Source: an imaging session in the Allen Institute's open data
# Somatostatin cells in mouse visual cortex respond more strongly after a flick of the eye

A mouse watches the same photograph flash again and again, waiting for it to change. In its primary visual cortex, a group of inhibitory neurons answers each flash, a little less as the repeats go on. Then, while the screen is blank, the mouse makes a saccade, a quick jump of the eye. The same photograph returns, and the cells respond about half again as strongly as before. Averaged over the session, that is a larger jump, though a briefer one, than they make when the photograph really changes. The mouse licks no more than usual.

That is the most surprising result of this recording of 22 cells in one mouse. It belongs to a wider pattern. These cells showed little activity without something to look at, yet the size of their response to a well-known picture depended heavily on where the eye pointed, whether it had just moved, and whether the legs were running.

## The cells and the task

Somatostatin (Sst) interneurons inhibit the dendrites of pyramidal cells, the main excitatory neurons of cortex. From other work, they receive pyramidal input through synapses that strengthen briefly with repeated use, and they are inhibited by a second class of interneuron, the VIP cells. In layer 4 of visual cortex, their responses grow as a stimulus becomes familiar over days (Hayden and colleagues, 2021).

Here, Sst cells carrying the calcium indicator GCaMP6f were imaged 31 times a second, 275 µm deep, at about the depth of lower layer 2/3. The mouse, a six-month-old male, was head-fixed on a running disc. For an hour, one of eight photographs flashed for 250 ms every 750 ms, and licking after a change of picture earned water. On 192 occasions a flash was skipped. Five minutes of grey screen came before and after the task, and ten plays of a 30-second film ended the session.

The pictures were very familiar, from 28 earlier sessions, but skipped flashes had occurred in only two. The mouse performed modestly. It caught 76 of 197 changes, falling from 56% in the first third of the hour to 21% in the last. It often licked too early, and also licked at 8 of 30 sham changes, in which the picture stayed the same.

Nineteen cells responded to most or all of the pictures, and population figures below refer to them. A typical cell's fluorescence rose about 7% per flash, and roughly six to twelve times more for its best picture than its worst. Together the cells identified the picture on 88% of held-out flashes, where chance is 12.5%. Their signals reached a fifth of peak height 64 to 108 ms after picture onset, and peaked near 280 ms. Their average order was reproducible (correlation 0.91 between halves of the data), although an individual cell's delay could differ by tens of milliseconds between pictures.

## After a saccade, every broadly tuned cell responds more

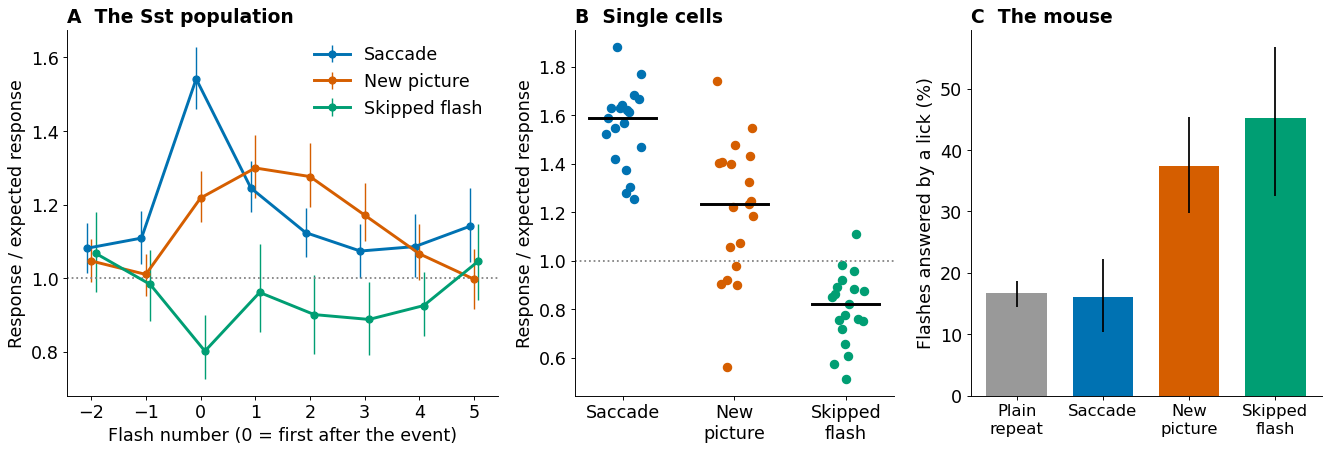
The figure compares the first flash after a saccade, a change of picture and a skipped flash. "Expected" means the response to a long-repeated picture under a steady eye, allowing for picture, eye position, running speed and pupil size. Error bars are 95% intervals.

The mouse made about 11 saccades a minute. After 257 that fell in the blank between two identical pictures, the population response was 1.54 times expected (interval 1.46 to 1.63). All 19 cells increased, by factors of 1.26 to 1.88. A plain comparison with the flash just before the saccade gave much the same answer, 1.50. The boost shrank to 1.25 on the next flash and 1.12 on the one after. A real change of picture gave only 1.22 (1.15 to 1.29), rising to 1.30 on its second showing. Its effect lasted longer, so that over four flashes the two events added about equally, roughly a quarter.

The saccade did little by itself. On the grey screen, 114 saccades produced no population response, and neither did 17 that came just before a skipped flash. Some picture had to arrive for the effect to show.

Saccades in one direction tended to accompany the start of running, and those in the other its end, but both boosted the response. The boost survived when the pupil did not dilate, when the mouse did not lick, when the brain barely moved, and when the glow of surrounding tissue was fully subtracted. Its size did depend on state, and saccades fell in stillness more often than changes did. During steady running, a saccade gave 1.33 and a change 1.13. In a still mouse both were much larger, roughly 1.5 to 2, with too few trials to rank them.

When it had not licked recently, the mouse licked after 16% of post-saccade flashes, no different from 17% of plain repeats and well below 37% of changes. A surge of Sst activity is therefore not enough to make this animal report a change.

Two mechanisms are plausible. A saccade moves the picture onto less adapted inputs. It also sends visual cortex a non-visual signal from the pulvinar, a thalamic nucleus (Miura and Scanziani, 2022). Several details suggest that fresh input is not the whole story. Small saccades were nearly as effective as large ones (1.50 against 1.68). Saccades within 250 ms of the flash did more than earlier ones (1.68 against 1.42). And the cells most boosted by a new picture were not those most boosted by a saccade (rank correlation −0.03). My guess is that a brief, shared rise in gain accompanies the eye movement, or the shift of posture that goes with it.

## Eye position changes which picture a cell prefers

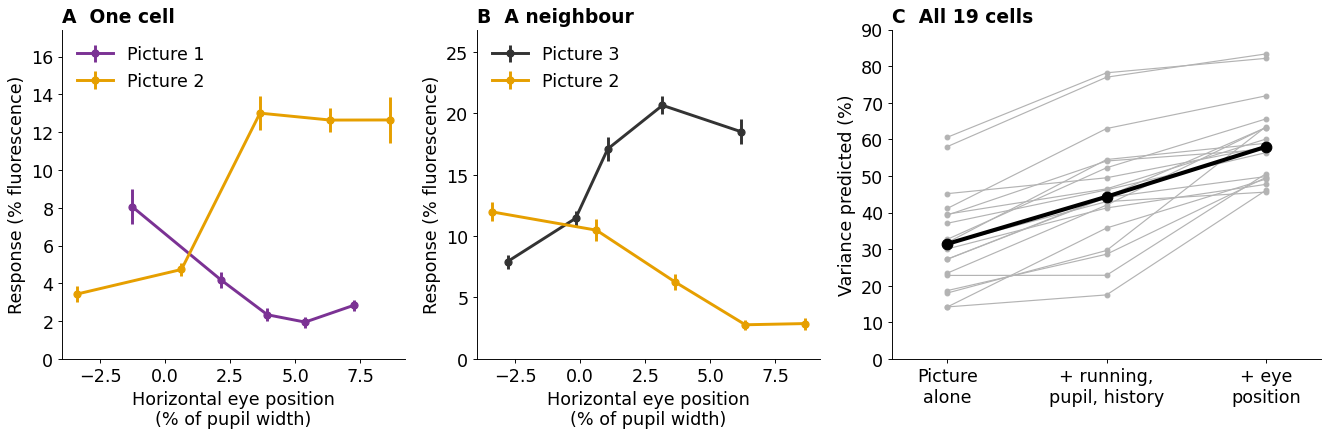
Between saccades, the eye rested at positions spanning about a fifth of the pupil's width, mostly horizontally. This was enough to reorder the cells' preferences. Panels A and B show two clear examples during running, with standard errors. Across the narrower range that the eye covered then, the first cell's response to one picture fell to a third, while its response to another more than tripled. For that second picture, a neighbouring cell went the opposite way and fell to a quarter.

Picture identity alone predicted a median 31% of a cell's flash-to-flash variance, tested on held-out stretches of the session. Running, pupil size, elapsed time and recent stimulus history brought this to 44%. Eye position raised it to 58%. Every one of the 19 cells gained, and gained more than with eye records shifted in time. In 11 cells, the same displacement of the eye reliably increased the response to one picture and decreased it to another. Neither general arousal nor movement of the brain would be expected to reverse sign with the picture.

The likely cause is simple: moving the eye brings a different part of the photograph into each cell's receptive field. Sst cells are known for responding to large stimuli, which might suggest that they report only a blurred average of local activity. These cells kept considerable spatial detail, and neighbours shared little of their picture preference (mean correlation 0.11). They probably draw on different sets of excitatory cells. A fifth to a quarter of the variability left unexplained by stimulus and state came down to where the mouse was looking.

## A pause weakens the cells, and some need repetition to get going

No cell responded to a skipped flash. Activity simply decayed. If the cells were merely tired by repetition, the extra rest should have enlarged the next response. Instead it fell to 0.80 of expected (0.73 to 0.90). Ten cells dropped reliably and none rose reliably. The drop was clear during running (0.68) and undetectable in a still mouse (1.08, from only 26 flashes).

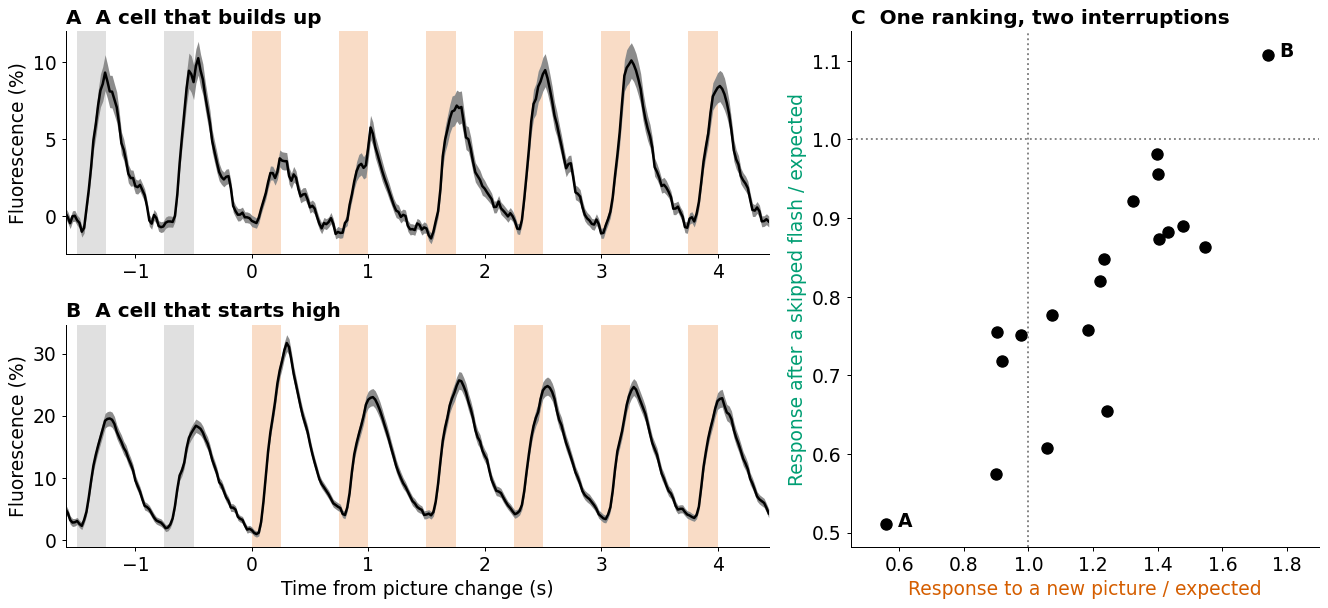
The cells differed in a consistent way. Panels A and B show the two extremes, with grey bands for the old picture and orange for the new. One cell gave only 0.56 of its expected response to a new picture and needed about five showings to recover. The other gave 1.74 at once and then declined. Twelve cells were reliably enhanced by a change, one was clearly reduced, and the rest lay in between.

This ranking held between early and late parts of the session (rank correlation 0.91) and, more loosely, between separate sets of pictures (0.58). It also predicted what happened after a skipped flash. Cells that responded least to a new picture lost most after a pause (0.84, panel C). The relation remained without the two extreme cells, and during running alone. It appears to be a continuum in how much a cell relies on an unbroken run of the same input.

Depressing and sensitizing Sst cells have both been described with sustained high-contrast stimuli, in proportions of about two to one (Heintz and colleagues, 2022). Here a similar difference appears with brief natural pictures separated by half-second blanks.

One candidate mechanism is that each flash primes the response to the next, and that the priming fades during a pause. In support, 18 of 19 cells responded more to a new picture when the preceding picture had driven them well. Strengthening synapses could do this, but so could leftover calcium acting on a nonlinear indicator. Another candidate is VIP inhibition. In this task, with familiar pictures, VIP cells ramp up their activity through a skipped flash (Garrett and colleagues, 2020), and so would be most active just as the picture returns. VIP cells were not recorded here.

When it had not licked recently, the mouse licked at 45% of these returning pictures, about as often as at real changes, although none of them was a change. It is tempting to blame the weakened inhibition. But the cells were just as weakened when the mouse withheld its lick (0.74).

## Running amplifies vision and limits its fading

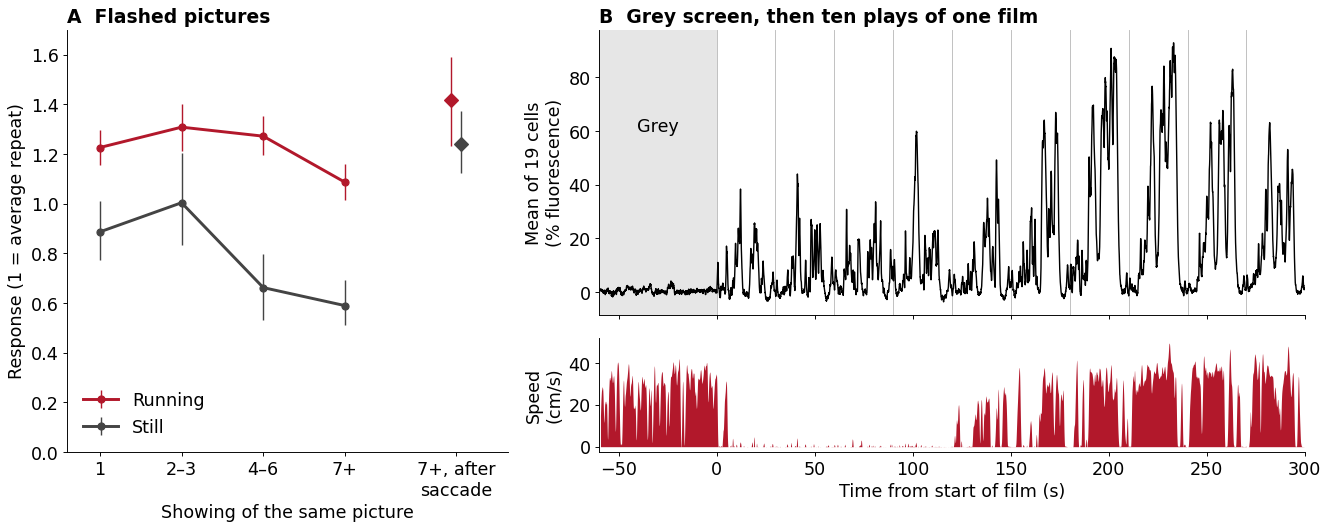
Running raised the response to repeated pictures by a median factor of 1.85, ranging across cells from no change to threefold. The effect was present in both halves of the hour. It remained at about 1.6 after allowing for pupil size, eye position and time in the session.

The gain was not constant (panel A). For the first showing of a picture, the running response was 1.4 times the still response, although only about 30 changes found the mouse still. From the seventh showing onward it was 1.8 times, because responses faded by about a third in the still mouse and only about a tenth in the running one. After a saccade the gap narrowed to 1.14 (0.96 to 1.34). One eye movement in a resting mouse brought the cells up to about their usual running level.

Running alone did almost nothing. When the task ended, the cells fell quiet in about a second. The mouse ran on at an average of 27 cm/s for five minutes of grey screen, and 17 of the 19 cells produced no detectable calcium event, against a typical 30 in five minutes of the task. Weak or steady firing would have been missed, since only about 8% of flashes produced an event large enough to count.

Running is known to increase Sst responses to visual stimuli (Pakan and colleagues, 2016; Dipoppa and colleagues, 2018). Dipoppa and colleagues also found increased activity on a grey screen, which was barely visible here, at a median of half a percent of fluorescence or less. The pattern fits their proposal that running strengthens the visual input to these cells. Running also shrank the relative effect of both a new picture and a saccade, and my guess is that it brings the cells nearer a ceiling.

## Parts of the film drive the cells harder than the photographs do

The film provided an accidental experiment (panel B). The mouse stopped running within seconds of its start, stayed still for four plays, and ran through most of the last four. Mean activity was about three times higher in the last four plays than the first four, and higher in all 19 cells. The time course of a typical cell also became more repeatable, with the correlation between plays rising from 0.57 to 0.90.

The threefold increase cannot be credited to running alone. The still plays came first, with persistent licking, a smaller pupil, a different eye position and poor eye tracking. Activity also fell by 40% or more over the last three plays while the mouse kept running.

During the running plays, the median cell peaked at about three times its average peak for its best photograph, also during running. Part of that is calcium building up under a stimulus that lasts longer than a flash. Allowing for the build-up leaves a factor of about two, and a cell's largest single flash response came close to its film peak. Continuous, moving input may recruit the cells' strengthening synapses better than isolated flashes do.

The cells agreed about which half of the film mattered: 91% of their activity fell within the same 16 seconds. The rest drove them weakly even when the mouse ran fast. Within that stretch they favoured different moments (mean correlation between cells 0.32), much as they favoured different photographs.

## The dip before a lick mostly follows the legs

Before the mouse licked at an unchanged picture, the Sst cells grew quieter. Across 315 such licks, the response to the preceding flash was 22% lower than when no lick followed. This looks like inhibition being withdrawn to permit a decision.

But the mouse was also moving slowly before those licks, at about 8 cm/s against 15. With running, pupil, eye movements and timing taken into account, the difference shrank to about 5% or less, hard to tell from noise. A dip of 5 to 10% remained two flashes earlier, and there was none on the flash that drew the lick. Caught and missed changes showed no consistent difference in response size.

Nor did the cells lose track of the picture on misses. They identified the new picture on 87% of changes that drew no lick, against 80% of those that did. That edge partly reflects running, which was commoner on misses and made the pictures easier to tell apart. On changes without a timely lick, the running mouse still braked by 7.0 cm/s, or about 4 if no late lick followed either, compared with 1.4 cm/s on plain repeats. Some misses therefore seem to have been seen, and the failure to lick probably arose beyond this circuit.

## Two cells each care about a single picture

Of the three remaining cells, one showed no picture response beyond the glow of its surroundings. The other two were remarkably selective.

One responded to 81% of the 464 flashes of a single photograph, and to 99% of them when the mouse ran. It responded to just one of the 4,154 flashes of the other seven. The film that drove its neighbours so hard barely affected it.

The other responded to the disappearance of a different photograph. Its signal began to rise about 130 ms after that picture ended and peaked late in the blank, when the other cells were falling silent. It gave no such response during the first 25 minutes of the task. Afterwards it responded to 39% of that picture's flashes during running, and 6% otherwise. Almost every response came with a wide pupil, which accompanied about a fifth of that picture's early flashes and three quarters of the later ones. Rising arousal may therefore explain part of the late appearance, and a drift in focus cannot be excluded, so it need not reflect plasticity.

These two may be unusual Sst cells with high thresholds and narrow inputs. They may also be another type. This mouse line labels a small share of fast-spiking interneurons (Hu and colleagues, 2013), although those are usually broadly tuned.

## What this suggests about the circuit

In this one patch of cortex, Sst cells carried a detailed account of what was on the retina, scaled by the animal's own movements. They showed no signal for an absent picture and little for the coming decision. If their calcium reflects their output, inhibition of pyramidal dendrites is strongest when the animal runs while the scene changes or has just shifted its gaze, and much weaker when it sits and stares at the same thing.

A tempting guess is that the extra inhibition after a saccade helps cortex discount a change the animal caused itself. The session fits that idea but cannot test it. The test would be to shift the picture by the size of a saccade while the eye stays still, and see whether the Sst cells, and the mouse, respond differently.

